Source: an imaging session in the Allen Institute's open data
# Inhibitory neurons in visual cortex keep reporting a motionless picture while the mouse guesses, runs and gives up

A picture that stops changing might be expected to fade from visual cortex, and broadly tuned inhibitory neurons seem an unlikely place to look for its details. In this mouse they kept those details. Twenty seconds after a striped pattern appeared, the inhibitory cells of one small patch still reported which way the stripes ran and, apparently, which stripes were black.

They did so while their overall activity was ruled by something else. The mouse, a beginner at its task, made an impatient guess every three or four seconds, and the average guess raised inhibitory activity almost as much as a real visual event. Later it ran, and later still it quit, and running and rest brought different cells forward. The summed activity of these neurons largely followed the animal's movements. The differences between them said what it was looking at.

## The cells and the task

Inhibitory neurons control when and where the excitatory cells of cortex can respond. From other work, parvalbumin cells mainly inhibit cell bodies, somatostatin cells inhibit dendrites, VIP cells inhibit other inhibitory cells, and the neurogliaform cells of layer 1 supply slow inhibition to the topmost dendrites. Here all classes carried the calcium indicator jGCaMP8s, so they were seen together but cannot be told apart.

The recording covers one hour in the primary visual cortex of an adult female mouse, in a column 400 µm wide, imaged in eight planes (two nearly coincident) about 11 times a second. It yielded 366 distinct cells with clear signals. "Superficial" below means the 109 cells at 36 and 96 µm, roughly layer 1 and the top of layer 2. "Deep" means the 157 cells at 240 to 304 µm, roughly lower layer 2/3. Activity is given as the percentage change in fluorescence (ΔF/F), an indirect and slowed measure of firing.

The mouse was in the first stage of learning to lick for water when a picture changes. In this stage a stationary grating fills the screen with no blank intervals (Groblewski et al., 2020). It turned by a quarter turn 297 times, among four positions: 0°, 90°, 180° and 270°. Licking too early postponed the next change, so a grating stayed up for anything from 7 to 86 s.

The hour fell into three states. For about 23 minutes the mouse **worked**, answering 73 of 76 changes. It also answered 9 of 11 sham changes, in which nothing happened, so its score alone shows little skill. Its timing shows more: the first lick came 0.25 to 0.65 s after 62% of real changes, against 16% of comparable moments without one. From minute 21 to 28 it mostly **ran** and ignored the task. After a short return to work, it **rested** from about minute 35 onward, answering none of 148 changes and leaving 15 free drops of water unlicked.

## 1. The pattern for a still grating does not fade

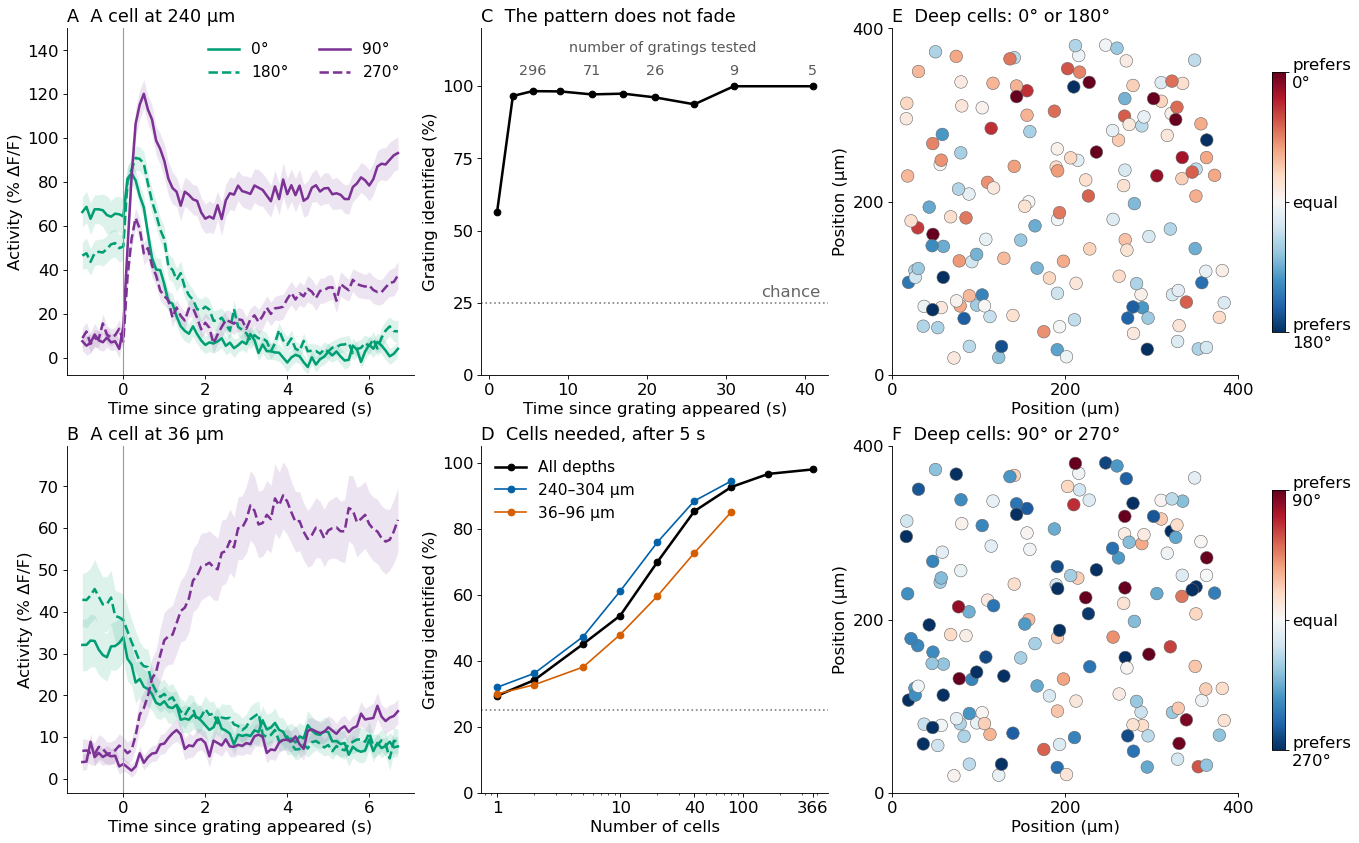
*A, B: two strongly selective cells; activity before time zero reflects the preceding grating. C, D: how often the grating can be identified on held-out trials; the lasting pattern takes about 2 s to form. E, F: deep cells seen from above, coloured by preference. Shading in all figures is the standard error.*

A change excited 319 of the 366 cells (87%, or 77% if the glow of surrounding fibres is subtracted in full) and suppressed 22. Sham changes drove none. In the resting mouse, the average response peaked at about 0.4 s and was gone within 3 s.

The individual cells, however, did not return to where they had been. Most settled at a level that depended on the new grating. Between 2 and 6.5 s after the change, 281 cells (77%) differed reliably among the four gratings. Some took seconds to get there, like the layer 1 cell in panel B, which had no initial burst at all.

Most cells were weak witnesses. In the typical selective cell, the grating explained 9% of the trial-to-trial variation. Together they were nearly infallible. Five seconds after a change, a weighted sum of their activity identified the grating on 98% of held-out trials, where chance is 25% and knowing only the orientation would give 50%. One cell gave 29% on average, 10 cells 54%, 40 cells 85% and 80 cells 93%. Forty deep cells did better than forty superficial ones, 88% against 73%. The population's mean activity gave only 31%.

The pattern then stayed. It identified 25 of the 26 gratings that could be tested after 20 s, and all 9 after 30 s. It was no weaker at 20 s than at 3 s. That is far too long to be the afterglow of the indicator. Nor did it need locomotion: at 5 s it was right on 89 of 90 trials in which the wheel stood still. A readout learned in the resting mouse was 94% correct in the working mouse, so the code survived both the change of state and the slow drift of the recording.

This is most likely continuing sensory drive, since the picture never left the screen. Small eye movements may keep refreshing it, and most of the longest presentations came while the mouse was fidgeting at work.

## 2. The cells seem to care where the stripes lie as much as how they are tilted

A grating turned through 180° has the same orientation as before. In the published protocol a black–white edge lies at the centre of the screen, so a half turn should simply swap black and white. The swap is irrelevant to the task, and a pure orientation detector would ignore it.

These cells did not. In their sustained activity, 245 (67%) distinguished at least one grating from its half-turned twin, and 168 distinguished the two orientations. The population patterns for twins were 97% as far apart as those for perpendicular gratings. The four gratings were also unequal: 154 of the 281 selective cells preferred 270°, and only 17 preferred 180°.

Among deep cells the preferences formed a rough map. Preference for 0° over 180° shifted along one direction across the cortex (correlation with position 0.36). Preference for 90° over 270° shifted along a direction about 100° away, give or take 40° (correlation 0.31). Both gradients exceeded those of shuffled positions, and both kept roughly the same direction during work, running and rest. Superficial cells showed no significant gradient.

Two crossing gradients are what perpendicular stripes should print onto the cortical map of visual space. The likely mechanism is that each cell pools input from a small region of the scene, which holds a bright bar, a dark bar or an edge. The excess of cells preferring 270° would then be an accident of where this patch looks. Receptive fields were not measured, so this is an interpretation.

The surrounding mesh of inhibitory fibres showed the gradients more strongly than the cell bodies did (0.87 and 0.77), and about 135° apart. Some of the cells' gradient could be leakage from it. Leakage would not readily explain close neighbours with strong opposite preferences, which are visible in panel F. Such individuality fits the finding that parvalbumin cells are wired most strongly with excitatory cells that share their selectivity (Znamenskiy et al., 2024).

## 3. A guess briefly recruits nearly as much inhibitory activity as a real change

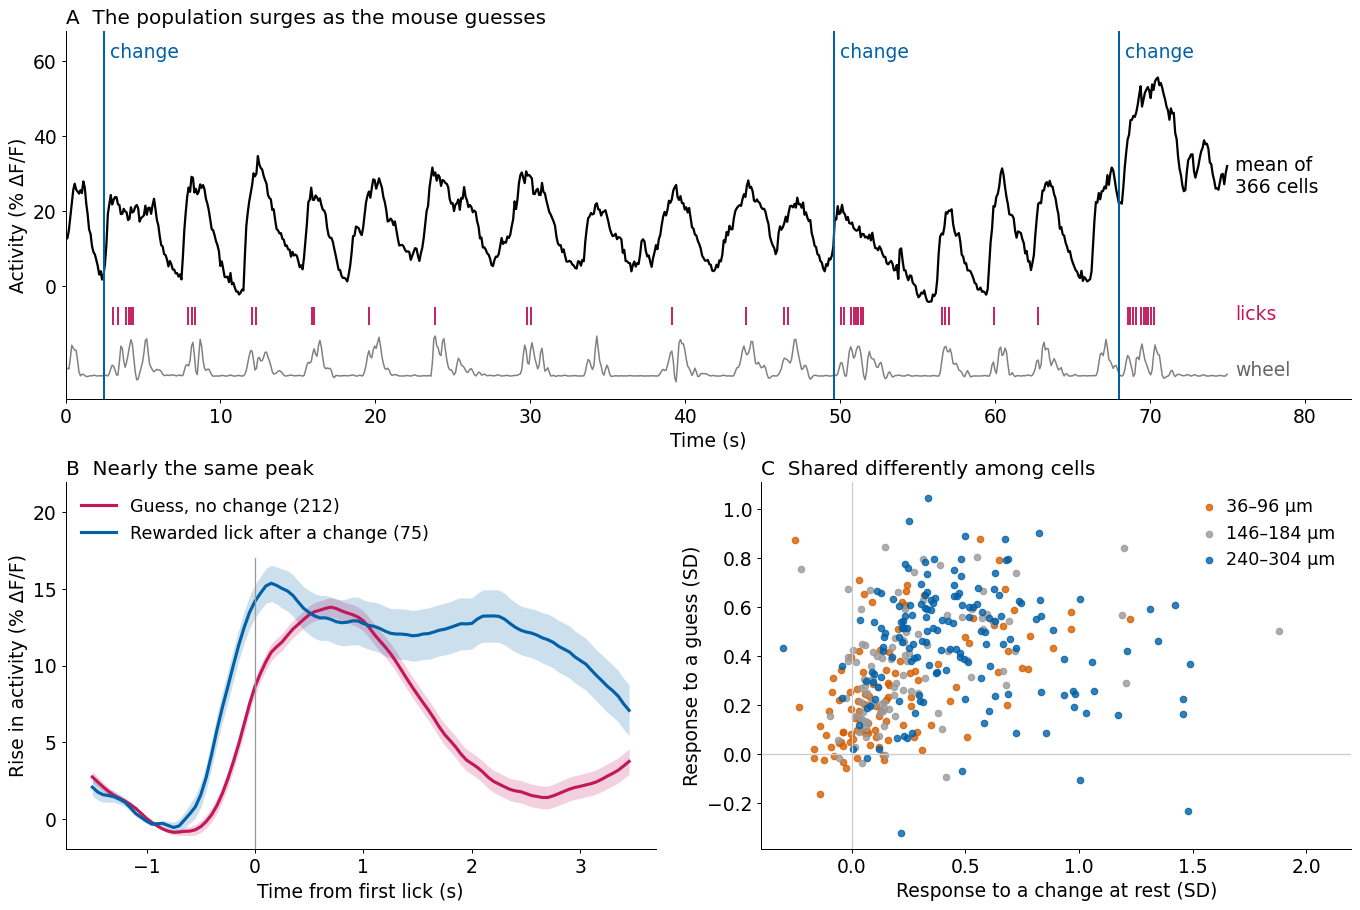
*A: 75 s of work, including 47 s with an unchanging screen. B: mean activity around the first lick. C: each dot is a cell, in units of its own standard deviation (SD).*

While waiting, the mouse produced short bouts of licking a median of 3.6 s apart. Nearly all of these guesses (208 of 212) came with a shove of the wheel. The inhibitory population rose and fell with this rhythm, in front of a screen on which nothing happened.

Guesses excited 329 cells (90%) and suppressed 6. Mean activity rose by 14% ΔF/F at its peak, compared with a longer-lasting 15% around a rewarded lick after a real change. The rise began about 0.3 s before the tongue touched the spout, at the same time as the wheel began to move.

The surge seems to belong to the body movement more than to the lick or any decision. Ten shoves without licking produced a similar rise, with nearly the same distribution across cells (correlation 0.90). Fidgets during rest also raised activity. A shift of focus is an unlikely cause: of 35 cells seen in two planes 4 µm apart, 34 brightened in both.

Guesses and changes drove the same cells in different proportions. A cell's response to a guess was highly repeatable (0.97 between halves of the data), yet only partly related to its response to a change at rest (0.29, or about 0.5 by rank). Before the lick, the population pattern separated real detections from guesses with a score of 0.93, where 0.5 is chance and 1 is perfect. Mean activity alone scored 0.71. A guess therefore does not look like an imagined change.

Unexpectedly, the surge carried the picture. The rise during a guess, taken by itself, identified the grating on the screen 78% of the time, where chance is 25%. Movement may turn up the gain on existing visual input. Alternatively, the eyes may move with the body and drag the stripes across the retina. Rapid eye movements are known to bring both visual and non-visual input to this area (Miura and Scanziani, 2022). Without eye measurements, these possibilities cannot be separated.

## 4. Deep cells report the change, and during running superficial cells add a slow second wave

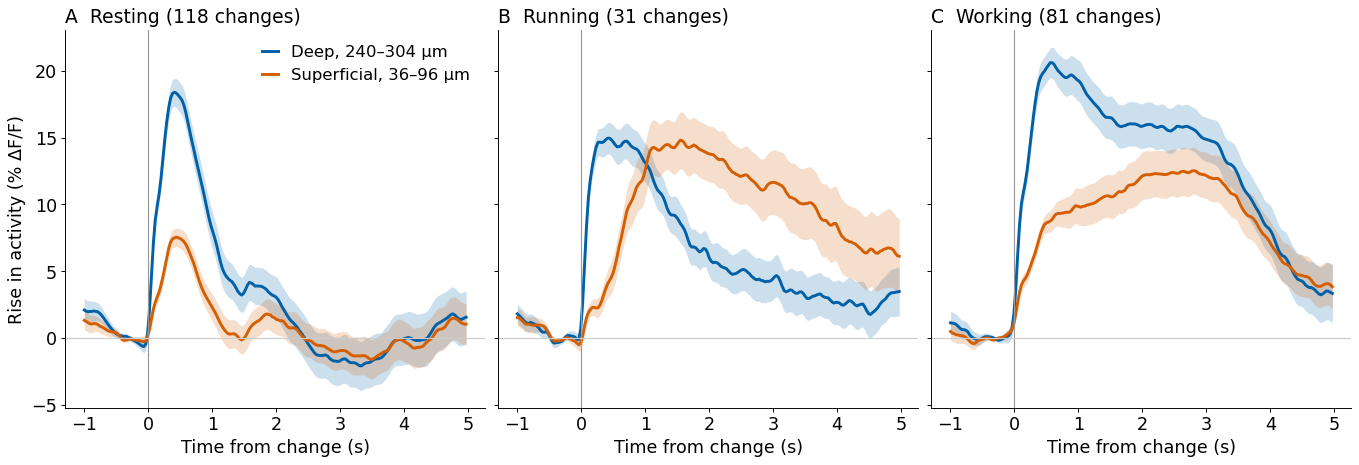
*Mean response to a grating change. A: trials with a still wheel. B: unanswered, unrewarded trials. C: includes five changes with free water.*

The immediate response grew with depth. A change excited 96% of deep cells and 71% of superficial cells, and the median response over the first 0.8 s was 13% against 4% ΔF/F. In its first 0.3 s, the deep response barely depended on behaviour: 12% during work, 12% during running and 11% at rest. Running, which is known to enlarge many visual responses in this area, did not enlarge this one, though the already bright indicator may have had less room to rise. And when the mouse stopped answering, the change was still arriving in cortex at nearly full strength.

The following seconds depended strongly on state. At rest, both depths peaked together at about 0.4 s and subsided. During running they came apart. Deep cells still peaked at 0.4 s, but superficial cells hardly moved at first and then climbed to a peak at about 1.6 s. Between 1.5 and 3.5 s after the change, superficial activity was raised by 12% ΔF/F during running, by 12% during work, and by 0% at rest. Deep activity was raised by about 6% during running but by 16% during work, when the mouse was moving and drinking. Only during running, then, was the late wave mainly superficial.

That wave needed neither reward nor a lick in answer, because the 31 running trials had neither. The mouse did notice these changes, braking briefly from 13 to 9 cm/s and then rebounding. But similar swings of speed without a change produced no wave, and it was as large on the 17 trials in which the mouse ended up slower. The exact delay is uncertain, because the fibres around superficial cells respond quickly and blur it, but the late peak is present with or without correction for them.

A plausible reading is that deep cells receive fast visual excitation from layer 4 and their local neighbours, whereas superficial cells receive more of a slower alerting signal. Acetylcholine from the basal forebrain and feedback from other areas both reach the top of cortex and are candidates. On this reading, an ignored change can still alert an already active animal.

## 5. When the mouse settles, a minority of upper cells comes forward

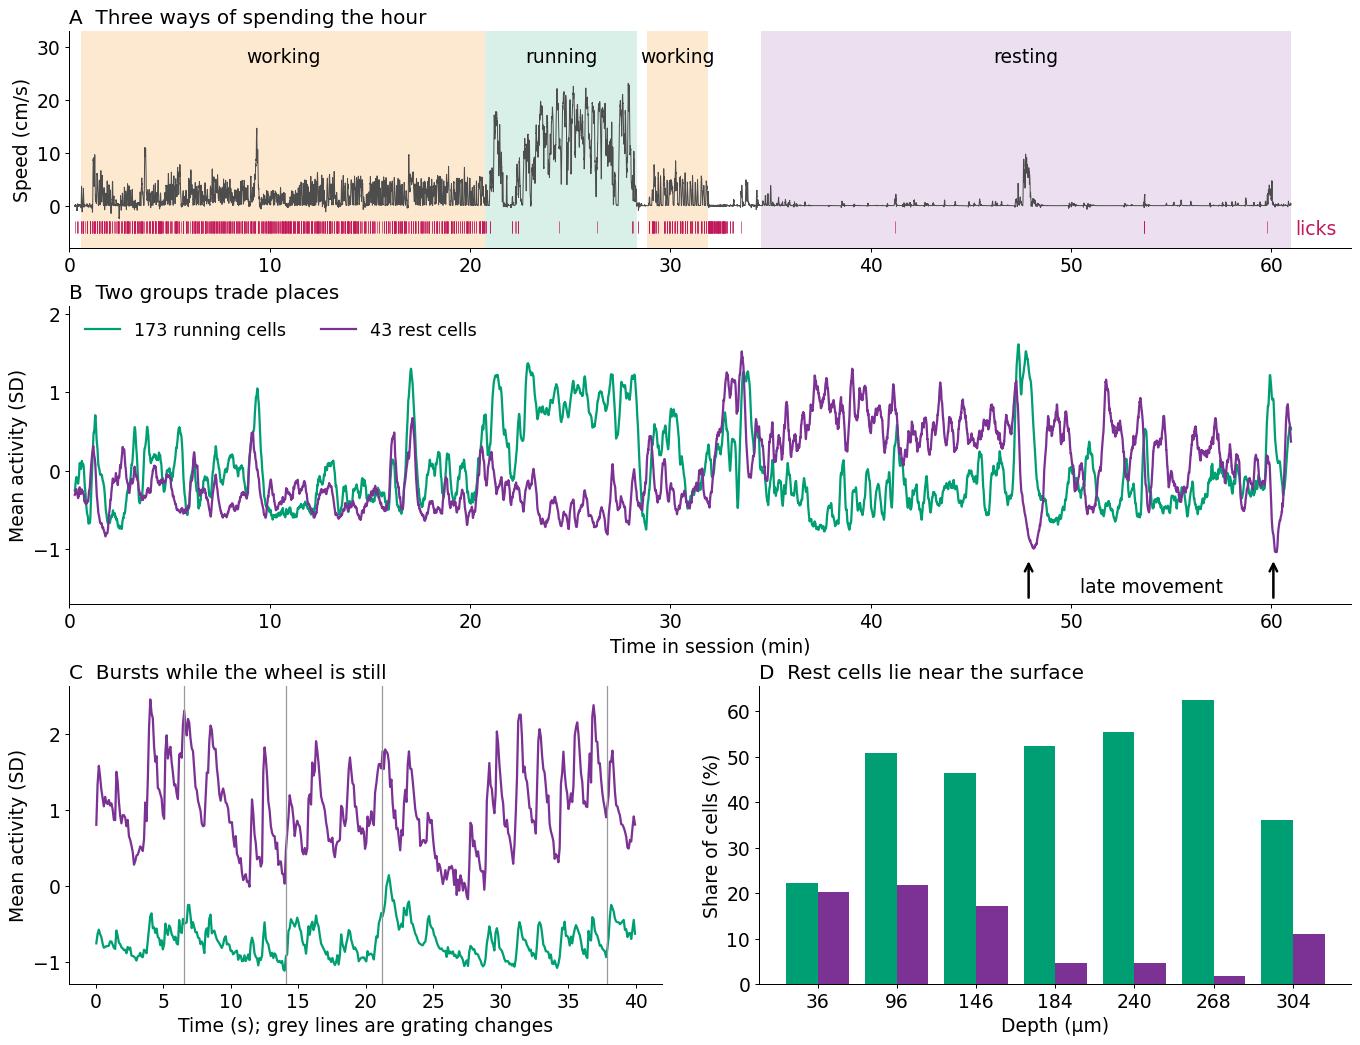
*A: behaviour across the hour. B: mean activity of the two groups. C: 40 s of rest. D: the groups by depth. Colours in C and D are as in B.*

Sustained running raised mean inhibitory activity from 20% to 38% ΔF/F. Work and rest had the same mean, 20%, but it was shared differently among cells.

Counting cells whose activity in one state exceeded both others by half a standard deviation, 173 (47%) favoured running, 43 (12%) favoured rest, and only 5 favoured work, which mixed movement with pauses. The boundaries are soft: other reasonable baselines give about 30 to 65 rest cells. Rest cells had a median activity of 11% during work, 7% during running and 43% during rest, when they supplied about a quarter of the summed signal. They made up 20% of cells down to 150 µm and 5% of those below.

Their rise began around minute 32, when the wheel stopped and the mouse earned its last reward, about a minute before its licking died away. Drift does not explain it. Two late bouts of movement, which played no part in defining the group, reversed the switch. After a brief initial rise, all 43 rest cells fell below their resting level, while 170 of the 173 running cells rose. The rest cells then took 30 to 40 s to recover. Pauses between guesses lasted only about 2 s, so these cells may follow prolonged stillness rather than quitting itself.

At rest these cells were active in shared, irregular bursts, typically 2 s apart, with the wheel still and the screen unchanged. Most other cells joined in more weakly.

Other work offers a possible identity. Running suppresses parvalbumin cells more often above 300 µm, a range covering nearly this whole column, than below (Dipoppa et al., 2018). Inhibitory subtypes that favour resting, oscillating states also express more inhibitory acetylcholine receptors (Bugeon et al., 2022). The rest cells may be such types, released as acetylcholine falls and driven by synchronous bursts in the local network. That is a guess, and some of them lie at 36 µm, where parvalbumin cells are not expected.

## 6. Depth matters more than sideways distance

With the average response to the gratings set aside, inhibitory cells still fluctuated together across the whole field. Pairs at the same depth had a correlation of 0.33 when less than 40 µm apart and 0.31 when more than 250 µm apart. Pairs separated by more than 150 µm in depth had a correlation of 0.24, and lying directly above one another barely helped. About half of this gap arose because the topmost and deepest cells followed the common signal weakly. A preference for their own depth was clearest in cells at 240 and 268 µm, and absent at 36 µm.

Shared optical background within a plane is unlikely to be the whole reason, since pairs in nearby but separate planes reached 0.30. A weak local structure lay beneath the common signal: without that signal, same-depth correlations fell from 0.08 to 0.03 with distance.

The coupling also depended on state. Across all pairs it was 0.27 during work and 0.26 at rest, but 0.15 during running, when the cells were most active. Widely spreading inputs that differ by layer, acting on a mix of cell types that also differs by layer, would produce this arrangement. Guesses probably supply the common pulses during work and spontaneous bursts supply them at rest, while steady running removes the pauses between pulses.

## 7. Almost no cell is indifferent

Twenty-five cells had no detectable immediate response to a change. More than half of them nevertheless distinguished the gratings in their sustained activity. Only 5 of the 366 cells, all in the upper half of the column, showed neither a change response nor a grating preference at any time tested. Stricter removal of background glow raises that to about 15.

Completely silent neurons could have escaped detection, but 53 of 58 additional faint cells also responded to changes. Such broad participation is expected if each inhibitory neuron samples many excitatory neighbours.

## What this suggests

In this one mouse, early in training, the same inhibitory cells carried a brief announcement of change, a lasting description of the scene, and large signals tied to movement and state. The first two were largely intact when the animal stopped responding, so its quitting is hard to blame on a loss of visual information here. What changed was the slow response at both depths and the balance between running cells and rest cells. One session cannot show whether learning shaped any of this, and excitatory cells were not recorded, so the effect of this inhibition on its targets remains unmeasured.

